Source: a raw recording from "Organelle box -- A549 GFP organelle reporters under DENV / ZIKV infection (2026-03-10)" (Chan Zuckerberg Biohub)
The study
Live A549 human lung adenocarcinoma cells, each well carrying one GFP-tagged organelle marker, were imaged in 3D every 6 h on a spinning-disk confocal under four conditions: two uninfected replicate wells, Dengue virus and Zika virus.

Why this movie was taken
It is one uninfected control field (well B1) among many fields filmed with this marker, collected so that infected wells can be compared with controls; it was not chosen for what it shows and may be uneventful. Left panel: GFP-tagged NPM1, a nucleolus marker, as the archive's maximum projection, which may not span the whole cell depth. Right panel: label-free phase of the same field, one plane, reconstructed from brightfield. Scale 0.353 µm per pixel. Only 4 frames, at 0, 6, 12 and 18 h after the first, so cells can move, divide or detach unseen between frames. Fluorescence is reduced in size and shown at gamma 0.7 with fixed contrast; the brightest parts can saturate. No correction for bleaching, drift or focus was added. Fields of one well may overlap and are not independent replicates.

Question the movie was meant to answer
Without virus, what do the NPM1 signal, and the number, shape and arrangement of the cells, look like over 18 h, as a baseline for the infected wells?

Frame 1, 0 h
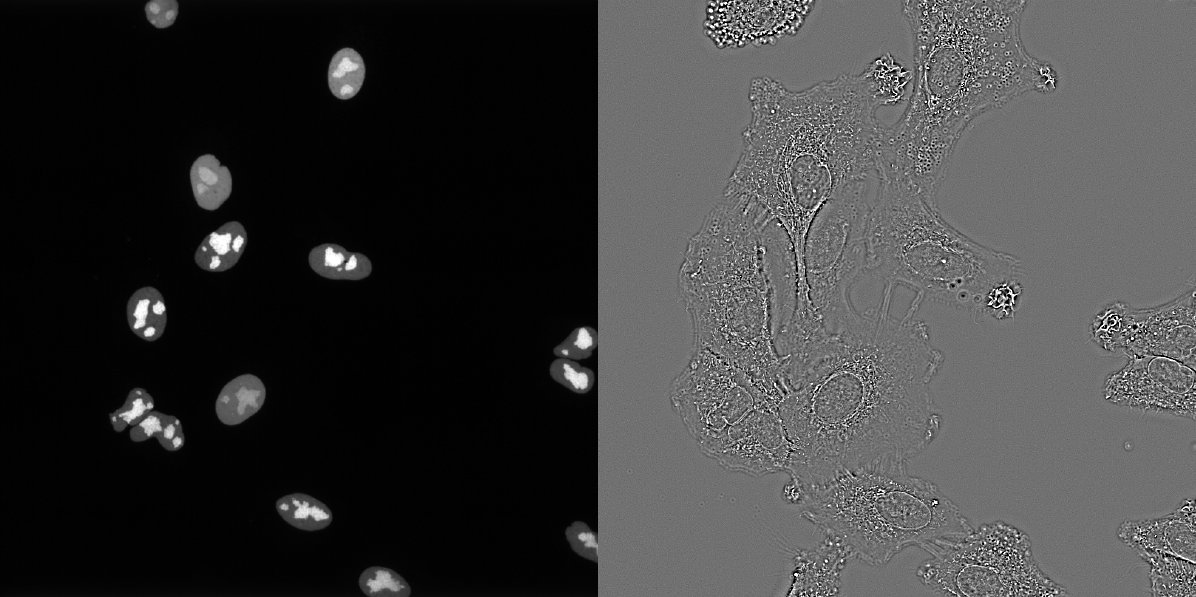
These A549 cells are making ribosomes, and tagged NPM1 reports where much of that assembly takes place. From other work, NPM1 forms pentamers that bind rRNA and ribosomal proteins, and helps condense the nucleolus's outer granular component (PMC5827731), where pre-ribosomal subunits mature. It exchanges with a nucleoplasmic pool, so its distribution responds to rRNA synthesis, stress and the cell cycle. This uninfected well asks how much NPM1 and the cells vary without virus.

About 14 nuclei are in view, all with recognisable nucleoli, so no cell is visibly in mid-mitosis, when nucleoli disassemble. The cells fall into two groups. Ten nuclei concentrate NPM1 about 3.5- to 5-fold in one to several large, irregular nucleoli over a weak nucleoplasmic pool, consistent with active ribosome production. The other four hold a brighter nucleoplasm, with nucleoli only about twice as bright: the notched nucleus, a large oval one, the nucleus of a vesicle-rich cell and that of a rounded edge cell. Extra reporter alone would not easily dim nucleoli as well, so cell-cycle stage, mild nucleolar stress or a lasting difference in NPM1 partitioning are candidates; one frame cannot decide. Two lobed nuclei lie against each other, perhaps daughters of a recent division.

In phase, most cells are flat and spread in a loose cluster, with about half the substrate open. The rounded, granular edge cell keeps nucleoli, so it is probably retracting or stressed rather than in mid-mitosis.

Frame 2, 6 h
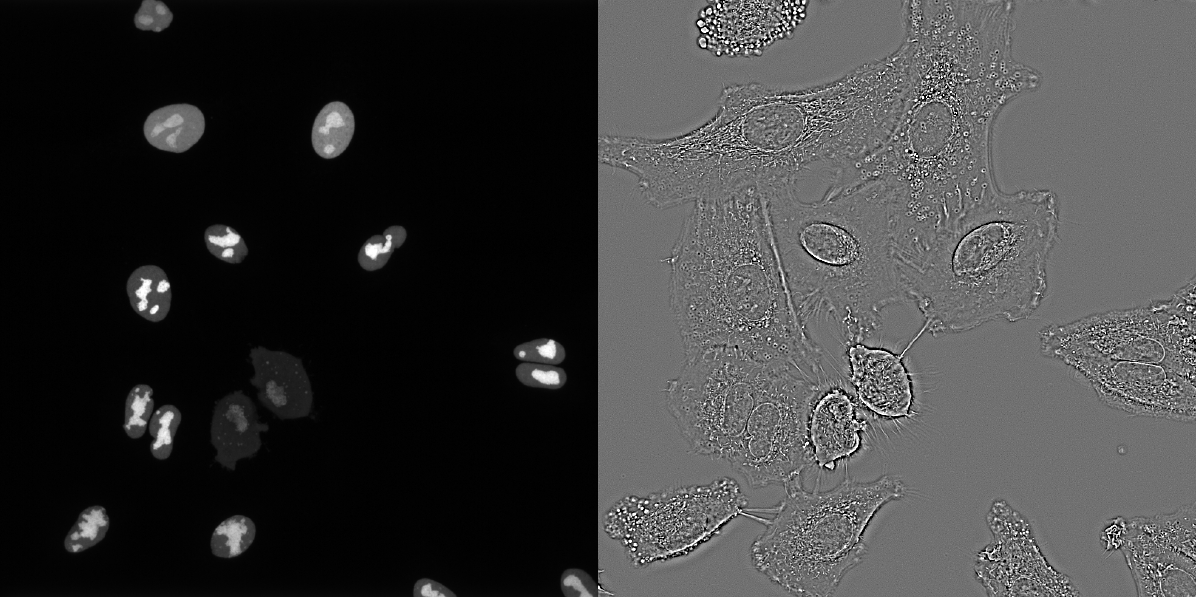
One cell has divided, and its daughters are caught late in mitosis or early in mitotic exit. The large oval nucleus with dim nucleoli is gone, and two small, rounded cells joined to the substrate by fine retraction fibres now sit in its place, most likely its daughters. NPM1 fills their cytoplasm, with a brighter, grainy central patch and small cytoplasmic foci. From other work, CDK1 phosphorylates NPM1 in mitosis as nucleoli disassemble, and some NPM1 then coats the chromosomes (PMC4032110) or enters nucleolus-derived foci, before returning to new nucleoli. Their low brightness probably reflects dilution through the cell.

The parent's brighter nucleoplasm could have been premitotic, but the notched nucleus, probably now the smooth nucleus farther up, a third larger in outline, keeps that pattern without dividing, as do the vesicle-rich cell and the rounded edge cell. A lasting difference between cells therefore becomes more plausible than a passing cell-cycle stage.

Elsewhere nucleoli persist while cells migrate and nuclei deform. Two neighbouring nuclei near the middle of the cluster have each lost about a third of their outline and gained a bright phase rim, so they have probably rounded up and thickened rather than lost material. One of them, bilobed before, is now more constricted, its nucleolus reaching into the waist. The granular edge cell stays round with nucleoli, further weakening a mitotic explanation.

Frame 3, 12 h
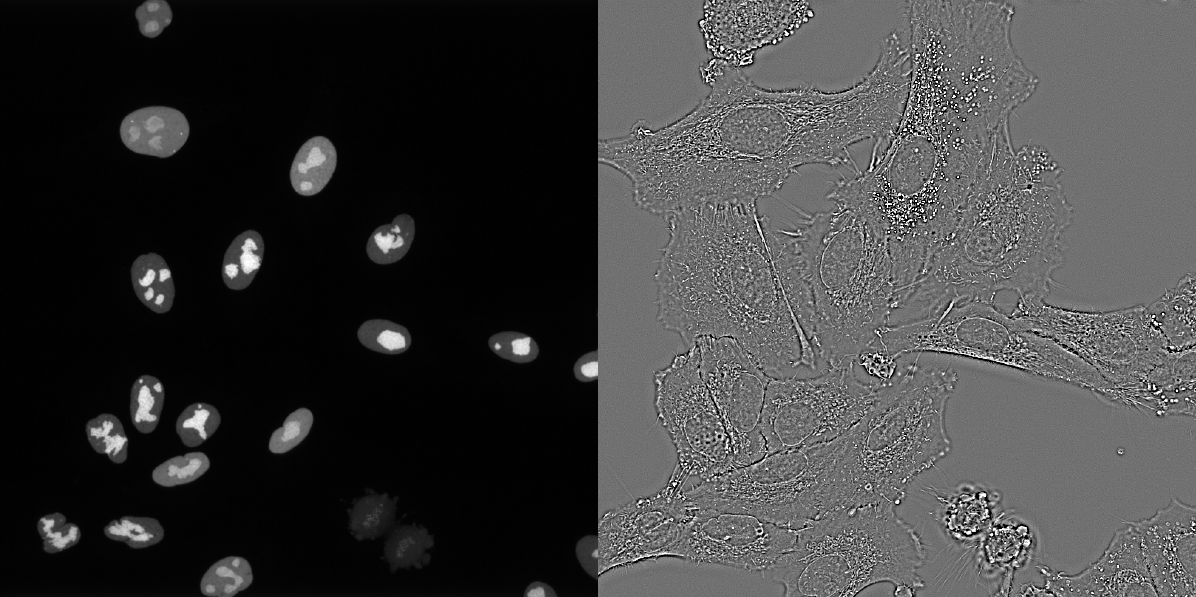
The 6 h daughters have most likely left mitosis and rebuilt their nucleoli. Their rounded, dim forms are gone, and the flat cells now around that site all have nuclear NPM1 and distinct nucleoli. Two of these nuclei, probably the daughters, have one large nucleolus each and the brighter nucleoplasm of their parent, favouring an inherited difference in how NPM1 divides between nucleolus and nucleoplasm, though lineage is inferred across a 6 h gap. The lower-left group has gained nuclei, by division or migration.

A second cell has divided: two adjoining rounded, blebbing cells near the lower edge hold dim, dispersed NPM1 with a cluster of brighter grains at each centre. Their pairing, these central clusters and the retraction fibres favour late mitosis over apoptosis.

The closely paired nuclei beside the cluster have probably separated as one cell elongated toward its neighbours. The two nuclei that had shrunk have regained most of their outline, and the constricted one keeps only a small lobe, so the deformation was largely reversible. The large upper nucleus has enlarged by a further fifth, its nucleoli have faded toward the nucleoplasm and small foci have appeared; growth before mitosis or mild stress is possible. In the vesicle-rich cell beside it, the many vesicles already present earlier now look strongly refractile around the nucleus, perhaps lipid droplets; part of this could be a shift in focus. Its nucleoli persist.

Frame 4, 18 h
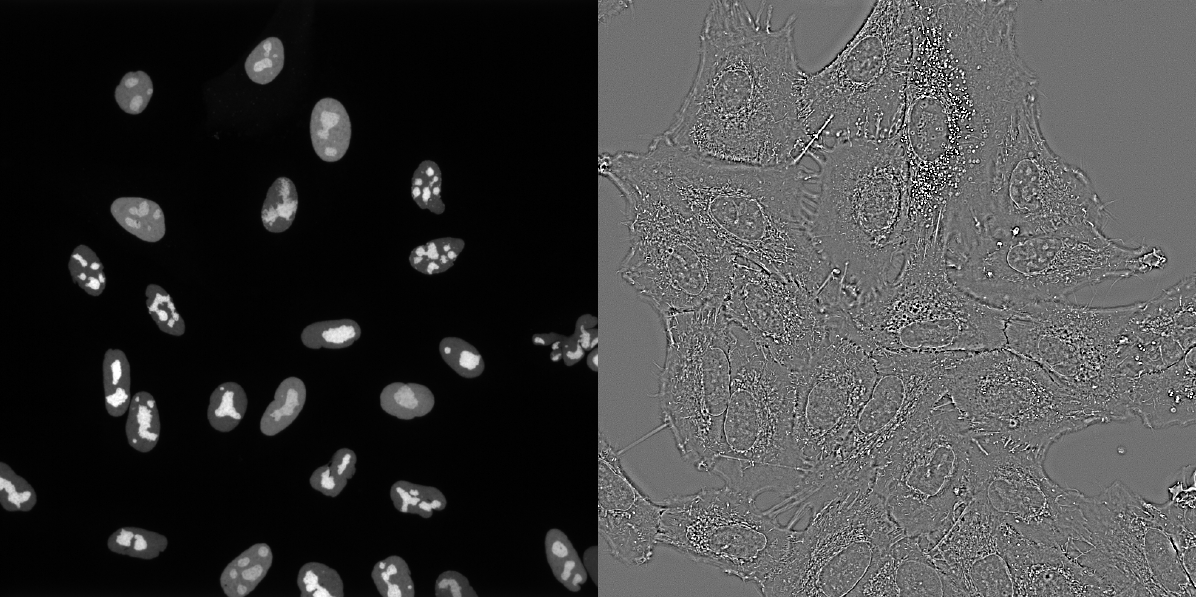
The culture keeps growing without virus. Nuclei rise to about 28, and the flat cells shrink the open substrate from about a third of the field to about a fifth, by division plus probable migration into the field.

The dim, rounded mitotic pair has gone, and nearby flat cells have strong nucleoli, so the pair probably re-formed them. In two places, a single 12 h nucleus is replaced by two, probably after unseen divisions. Both nuclei of one pair hold five or more separate nucleoli; in the other pair one nucleus holds four or five and its partner a linked ring. In other cells, a small nucleolus forms at each rDNA site and they later fuse (PMC6879204).

The large upper nucleus with faded nucleoli may also have divided: at its site is a nucleus a third smaller in outline, and a second small nucleus with the same bright nucleoplasm lies nearby. Both cells carry cytoplasmic NPM1 with small foci, which would fit recent mitotic exit. The second cell's is much stronger, so shrinkage of one nucleus and arrival of another cell remain possible.

The granular round cell seems to have spread flat, its nucleus keeping the same three nucleoli, making irreversible damage unlikely. The vesicle-laden cell still has its nucleoli, and the presumed 6 h daughters probably retain their brighter nucleoplasm.

One central nucleus now has ragged, dimmer nucleoli, perhaps from early mitotic disassembly or stress. At the edge, a strikingly lobed or fragmented nucleus lies among flat cells, perhaps after faulty mitosis. Controls therefore include abnormal NPM1 patterns too.

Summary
NPM1 concentrates in nucleoli, where, from other work, it helps form the granular component in which pre-ribosomal subunits mature, while exchanging with a nucleoplasmic pool. At 0 h, all of the roughly 14 nuclei have nucleoli, consistent with ongoing ribosome production in spread, loosely clustered cells. They form two groups: most concentrate NPM1 about 3.5- to 5-fold in nucleoli, and four only about twofold.

At 6 h, one cell has divided: its presumed daughters are rounded, and NPM1 is spread through their cytoplasm with a dim central patch and small foci, as expected after nucleoli disassemble. By 12 h, their dispersed signal has gone and flat cells nearby have nuclear NPM1 and nucleoli, so the daughters have probably rebuilt them. A second rounded pair shows the same dispersal and is gone by 18 h. Two other 12 h nuclei are each probably replaced by two by 18 h, and the large upper nucleus may also have divided.

Nuclei in view double to about 28 as division, and probably migration, raise cell cover from about half to nearly four fifths of the field. Nuclear shape stays flexible: two nuclei that shrank in outline by about a third at 6 h, one of them constricted, have largely recovered by 12 h.

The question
The movie answers it partly. Without virus, NPM1 stays mainly in bright, irregular nucleoli over a weaker nucleoplasm in every frame, but about a fifth to a third of interphase nuclei have a brighter nucleoplasm and nucleoli only about twice as bright (4 of 14 at 0 h, 7 of 28 at 18 h). Three other uninfected fields show the same two groups, with the second making up about a sixth to over half of nuclei, so this pattern alone should not be read as infection. Dispersed NPM1 appears in rounded, paired cells, best explained by division (6 and 12 h). In another field of this well, however, single granular or flat cells keep NPM1 dispersed for hours, so dispersal without pairing need not mean mitosis. The cells remain mostly flat, migrate and join into a broad sheet that still leaves about a fifth of the field open at 18 h. A round granular cell (0–12 h), a vesicle-laden cell (0–18 h) and a fragmented-looking nucleus (18 h) occur without virus. One field, 6 h gaps and uncertain lineages prevent estimates of how often such states occur. Absolute NPM1 levels are also out of reach, because the projected signal falls when nuclei round up and small parts of the brightest nucleoli saturate.

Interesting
1. Both nuclei of one presumed sister pair at 18 h have five or more separate nucleoli, whereas most other nuclei have one to three. Nucleolar number could mark time since mitosis, before fusion, which takes hours in other human cells (PMC6879204). Low to moderate confidence: a second pair is partly linked, its probable parent already had four, and the presumed 6 h daughters have one large nucleolus each within 6 h. Image every 5–10 min with a chromatin marker and follow nucleolar fusion.

2. The large oval nucleus that divided and its presumed daughters share a high nucleoplasmic NPM1 signal relative to the nucleoli, and the vesicle-rich cell and the rounded edge cell keep this pattern for all 18 h. A lasting, perhaps inherited difference fits better than transient stress or cell-cycle stage. Since their nucleoli are also dimmer and their total signal is not clearly higher, extra reporter alone explains it poorly; different tagging of NPM1 copies or a low rate of rRNA synthesis are guesses. Moderate confidence in the persistence, low in inheritance and cause. Track lineages, then measure tagged and total NPM1 and nascent rRNA (5-ethynyluridine) in the same cells; a low-dose actinomycin D control would show the stress pattern.

3. One edge nucleus at 18 h is strongly lobed or fragmented, yet its pieces contain bright NPM1. Faulty chromosome segregation could produce this; apoptosis or overlapping nuclei are alternatives. Low confidence, since it appears in one frame at the field edge. Stain lamin, DNA and cleaved caspase-3, and film dense time-lapse with labelled histone.

